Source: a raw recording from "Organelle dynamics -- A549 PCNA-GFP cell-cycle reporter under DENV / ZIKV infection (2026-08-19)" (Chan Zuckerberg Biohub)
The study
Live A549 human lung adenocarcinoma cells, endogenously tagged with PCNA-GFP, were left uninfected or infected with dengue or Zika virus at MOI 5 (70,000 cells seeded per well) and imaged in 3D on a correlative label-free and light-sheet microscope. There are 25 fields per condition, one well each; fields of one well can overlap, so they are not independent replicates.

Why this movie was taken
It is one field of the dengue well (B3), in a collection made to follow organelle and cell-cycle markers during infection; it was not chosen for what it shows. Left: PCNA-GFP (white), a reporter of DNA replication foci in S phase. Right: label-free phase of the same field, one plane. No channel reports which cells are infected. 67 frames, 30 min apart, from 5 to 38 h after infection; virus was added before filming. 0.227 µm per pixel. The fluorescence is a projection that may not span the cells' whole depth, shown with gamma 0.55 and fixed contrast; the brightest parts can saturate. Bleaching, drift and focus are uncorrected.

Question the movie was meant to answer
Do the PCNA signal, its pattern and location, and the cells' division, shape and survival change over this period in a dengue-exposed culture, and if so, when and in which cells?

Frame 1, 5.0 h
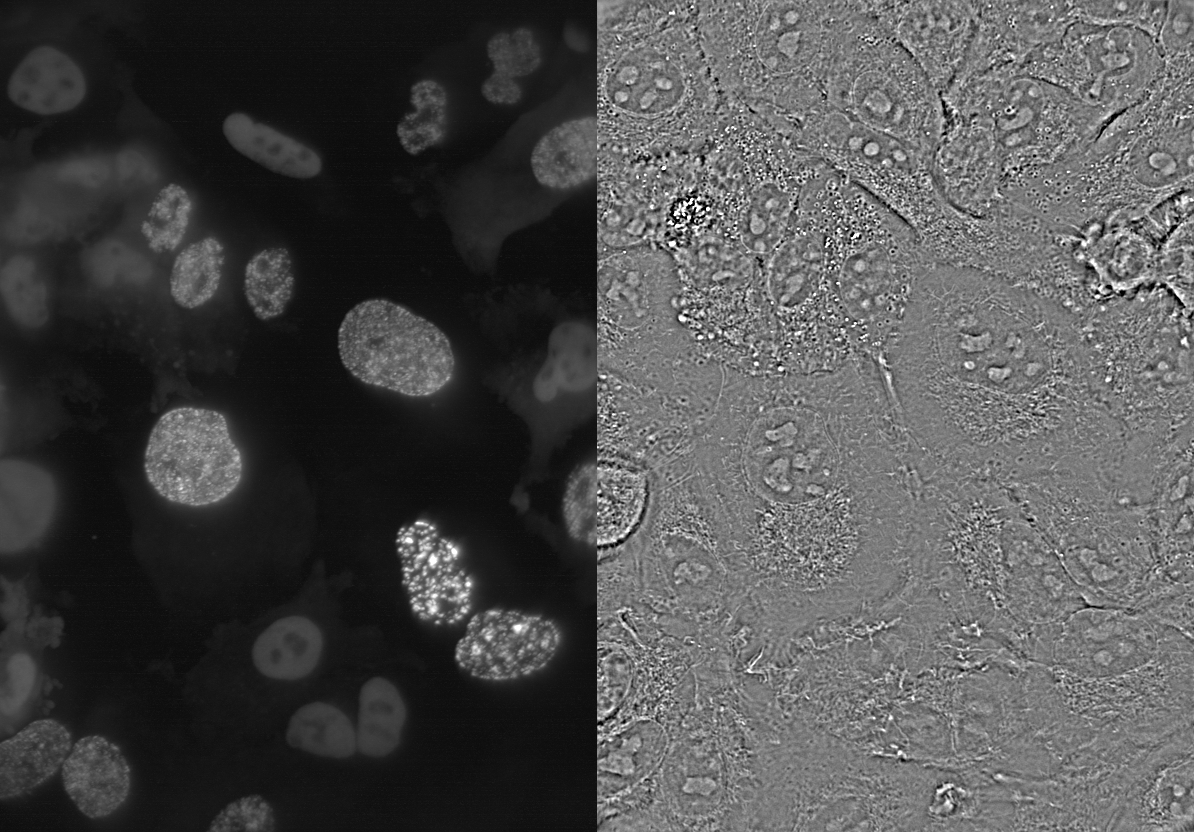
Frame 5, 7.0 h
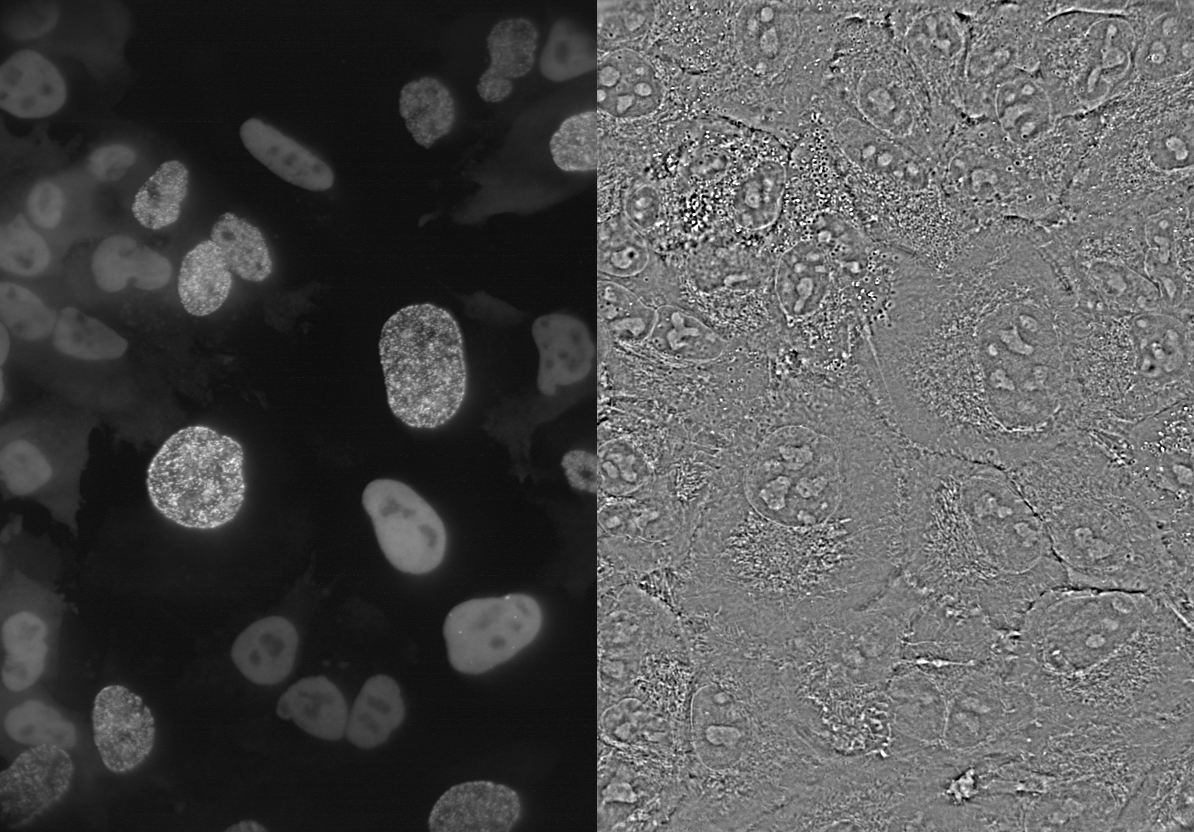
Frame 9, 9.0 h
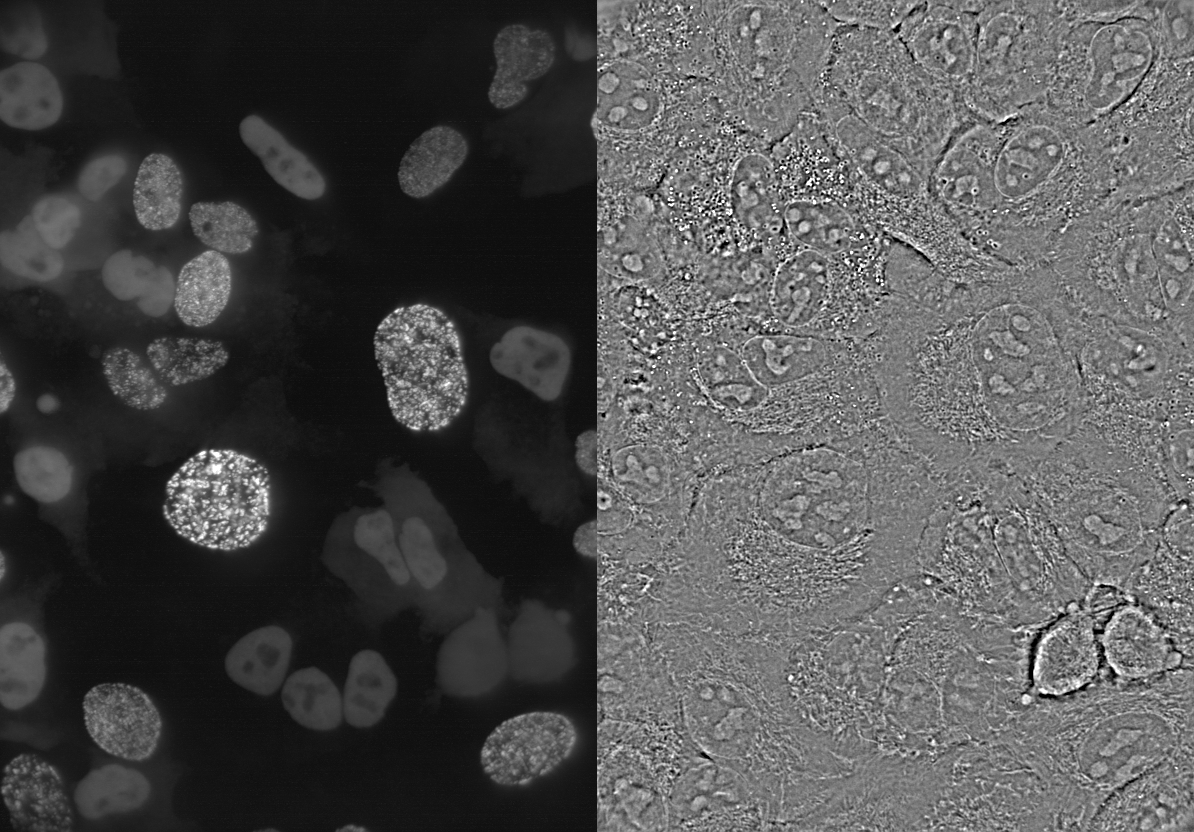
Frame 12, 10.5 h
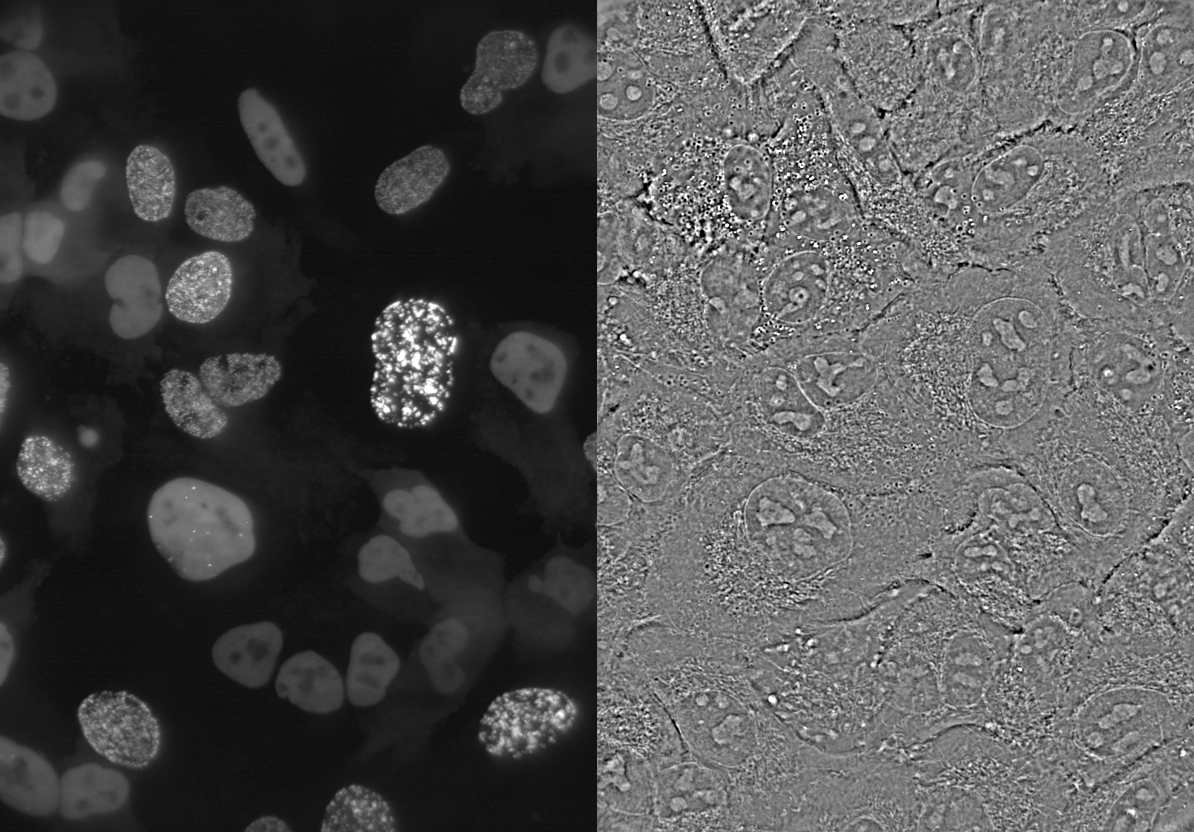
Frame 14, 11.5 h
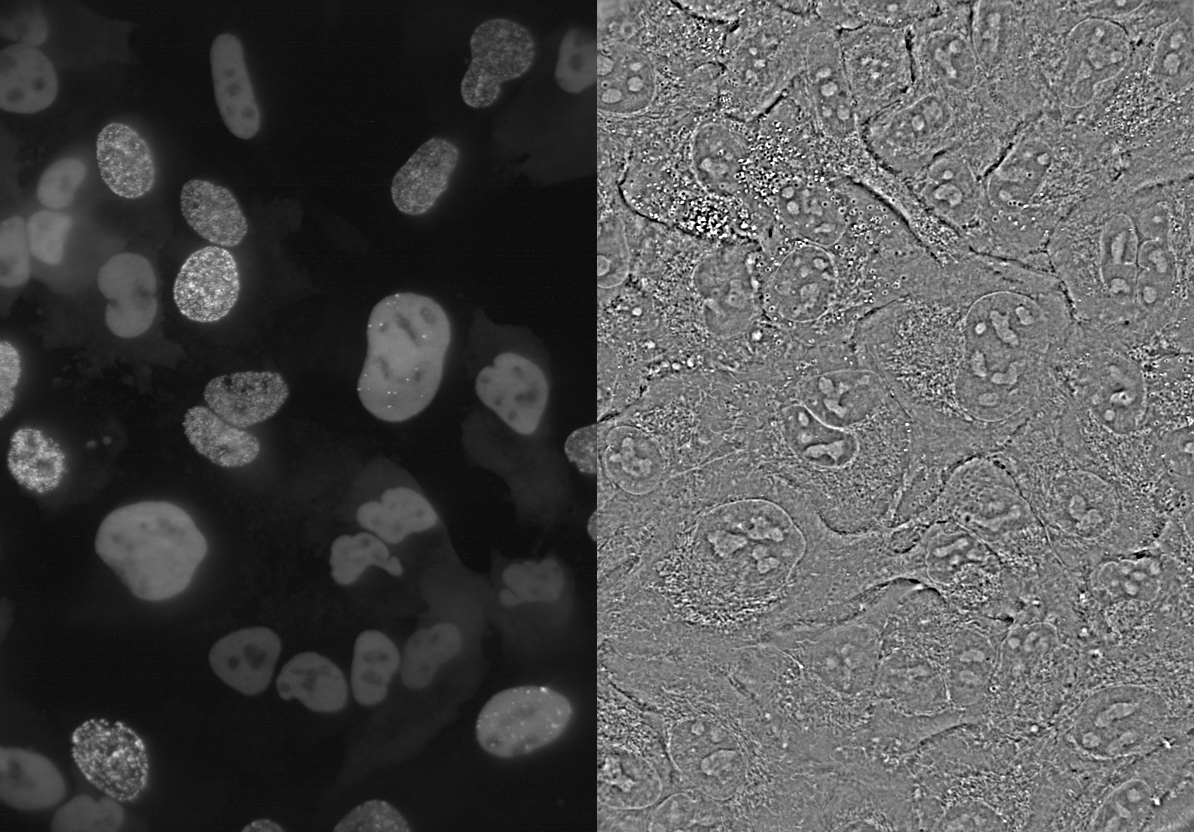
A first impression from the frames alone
Very long S phases that were already running at 5 h, yet ended with a normal coarse stage. Seen: the surviving partner of the overlapping pair appears to carry PCNA foci from the first frame until about 21.5 h. It then passes through bright clusters to a smooth nucleus and divides at 27 h, so S lasted at least about 16.5 h. The brightest nucleus of the left cluster has foci from 5 h to about 17 h. The bright central nucleus looks textured from 5 h and clears at about 20.5 h, though its earliest frames are less certain. Beside them, the giants finish S by 10.5-12 h. Established: a HeLa S phase takes about 7 h. Inference: S was stretched in some cells already replicating when filming began, so late dengue damage alone is an awkward explanation. Slow forks, endogenous replication stress, effects of the tagged PCNA, light, or very early infection could each contribute. The notes stress only the 14 h pair that died; these nuclei show that a longer S can still be completed.

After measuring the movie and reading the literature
Sixteen-hour DNA copying is normal here
Some cells in the dengue-exposed dish spend about 16 hours copying their DNA, but all ten fully filmed cells from an uninfected dish took about as long (14.5 to 20.5 hours), so the long copying time needs no virus to explain it.

What cannot be tested comes first. The movies have no infection marker, no untagged cells, no sparsely lit well and no fork-speed measurement, and there is one well per condition. So the cause of a long S phase is open. Whether it needs dengue can be judged.

The first reader saw nuclei in a dengue-exposed A549 culture that were copying DNA at 5 h and still doing so at 17-21 h, then finished normally. Three of three nuclei that fit this description do so. The surviving partner of the overlapping pair has PCNA foci from frame 1 to frame 33-34, passes through large late clusters, turns smooth and divides at 26.5-27 h. The top nucleus of the left group has foci to 17 h and divides at 20-20.5 h. The central nucleus toward the upper right has foci to 20 h. These are lower bounds. The bright fourth nucleus does not fit: it nearly loses its foci at 14.5-16 h, regains them at 16.5 h and is dead by 17 h.

The first reader's yardstick was a 7 h HeLa S phase. The uninfected well, filmed alike, is the better one. There, 10 of 10 nuclei with both entry and exit filmed took 14.5-20.5 h, median 16 h. Seven of the ten share one field, so they are not ten independent cells. Six complete dengue-well S phases took 12-15.5 h, and a main-movie example was followed by eye.

Some measurements pull the other way. Two long dengue-well tracks reach at least 18 and about 21.5 h but lack a clean entry. Two uninfected nuclei reach the last stage after about 12.5-14.5 h. The main-movie 15.5 h value falls to 8.5 h at the strictest threshold because of haze. Complete cells alone suggest shorter S in dengue (p about 0.01), but including lower bounds gives p = 0.89. So I claim neither lengthening nor shortening.

The projection, gamma and bleaching cannot make thirty frames of foci, and the uninfected movies share them. They could shift an end point by a frame or so.

The first reader was right that late dengue damage is an awkward explanation and right to list slow forks, tag and light; very early infection is not needed. The nearest opened paper reports 7.2 h in HeLa and 16-20 h in hydroxyurea (PMC3447815). An abstract gives 5.8-30.7 h in human tumours (PMC2246793). What remains new is only a baseline for this line: S length in this dataset should be judged against its own uninfected wells. A reversible mid-S loss of foci, clear in one uninfected nucleus, is a minor lead.

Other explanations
1. Dengue, even early, stretched S in these cells. For: they are in the dengue well, and two long dengue-well tracks (B_3_0008 track 85, at least 18 h, partly off-frame; track 120, about 21.5 h, no clean entry) exceed most controls. Against: 10 of 10 complete uninfected S phases are 14.5-20.5 h. About 0.05; a virus effect in single cells cannot be tested without an infection marker.

2. Tracking swap or segmentation artefact. Against: frame-by-frame images, no missing frames for A and C, both members of the crossing in S, isolated control nuclei of the same length. About 0.02.

3. Imaging light lengthens S in both wells. Not testable: all wells are lit alike. Weak evidence against: control S begun at frames 35-36 (15.5, 15.5 h) is no longer than S begun at frames 6-15 (14.5-20.5 h). As a contributor about 0.3.

4. Tagged PCNA, clone, or endogenous replication stress. Not testable here. As a contributor about 0.4.

5. Late dengue damage. Not needed: S was running at 5 h and is as long in uninfected cells.

6. Dengue S is shorter. Complete cells only: median 14 v 16 h with nine controls, rank p = 0.013, log-rank 0.015. Adding montage-seen lower bounds removes it: log-rank p = 0.89. Rejected.

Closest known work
Nearest opened: PMC3447815 (passages), live PCNA chromobody in synchronised HeLa. S averages 7.2 h (15 cells); hydroxyurea at least doubles it to 16-20 h. Same: S timed by PCNA foci. Differs: untreated S is half as long, and slowed cells kept a fine, early-like pattern instead of the normal coarse late stage seen here.

PMC6436092 (opened, passages): S about 6 h in cycling cells, about 9 h after quiescence; endogenous replication stress modulates DNA synthesis rate. Same: S length varies without a virus. Differs: far shorter.

PMC5464964 (opened, passages): endogenous mRuby-PCNA in RPE-1, expressed below untagged PCNA. Same kind of reporter; the passages retrieved gave no S duration.

PMC2246793 (abstract only): S of 5.8-30.7 h in human tumours, so 16 h is within known values.

PMC10620154 (abstract only): imaging light prolongs mitosis; the abstract does not mention S.

Left as new: only a baseline number for this one line and set-up. I found no single-cell S length for A549 in print, in a limited search.

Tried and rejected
The automatic list of S runs holds runs of 7-10 h; several checked are edge exits, weak texture or track jumps (other2 track 65, other3 track 17, main track 70, which jumps about 340 px), so only montage-checked complete runs were counted. 'Dengue S is shorter' was rejected after adding lower bounds (p = 0.89). The gap finder was rejected as a rate measure because it missed B; of its other hits, main track 108 is near the top edge and unclear. The 7 h HeLa yardstick was replaced by the uninfected well. The contrast with giants finishing by 10.5-12 h was rejected: they were already in S at frame 1, so their length is unknown. Projection, gamma and bleaching: the score is contrast divided by mean after reversing gamma, bleaching would lower intensity and not create late coarse foci, and the controls have the same processing. Saturation can lower late CV but those frames are far above threshold. A partial projection could miss the first or last foci, shifting ends by a frame or so in both wells; it cannot create 30 frames of foci.

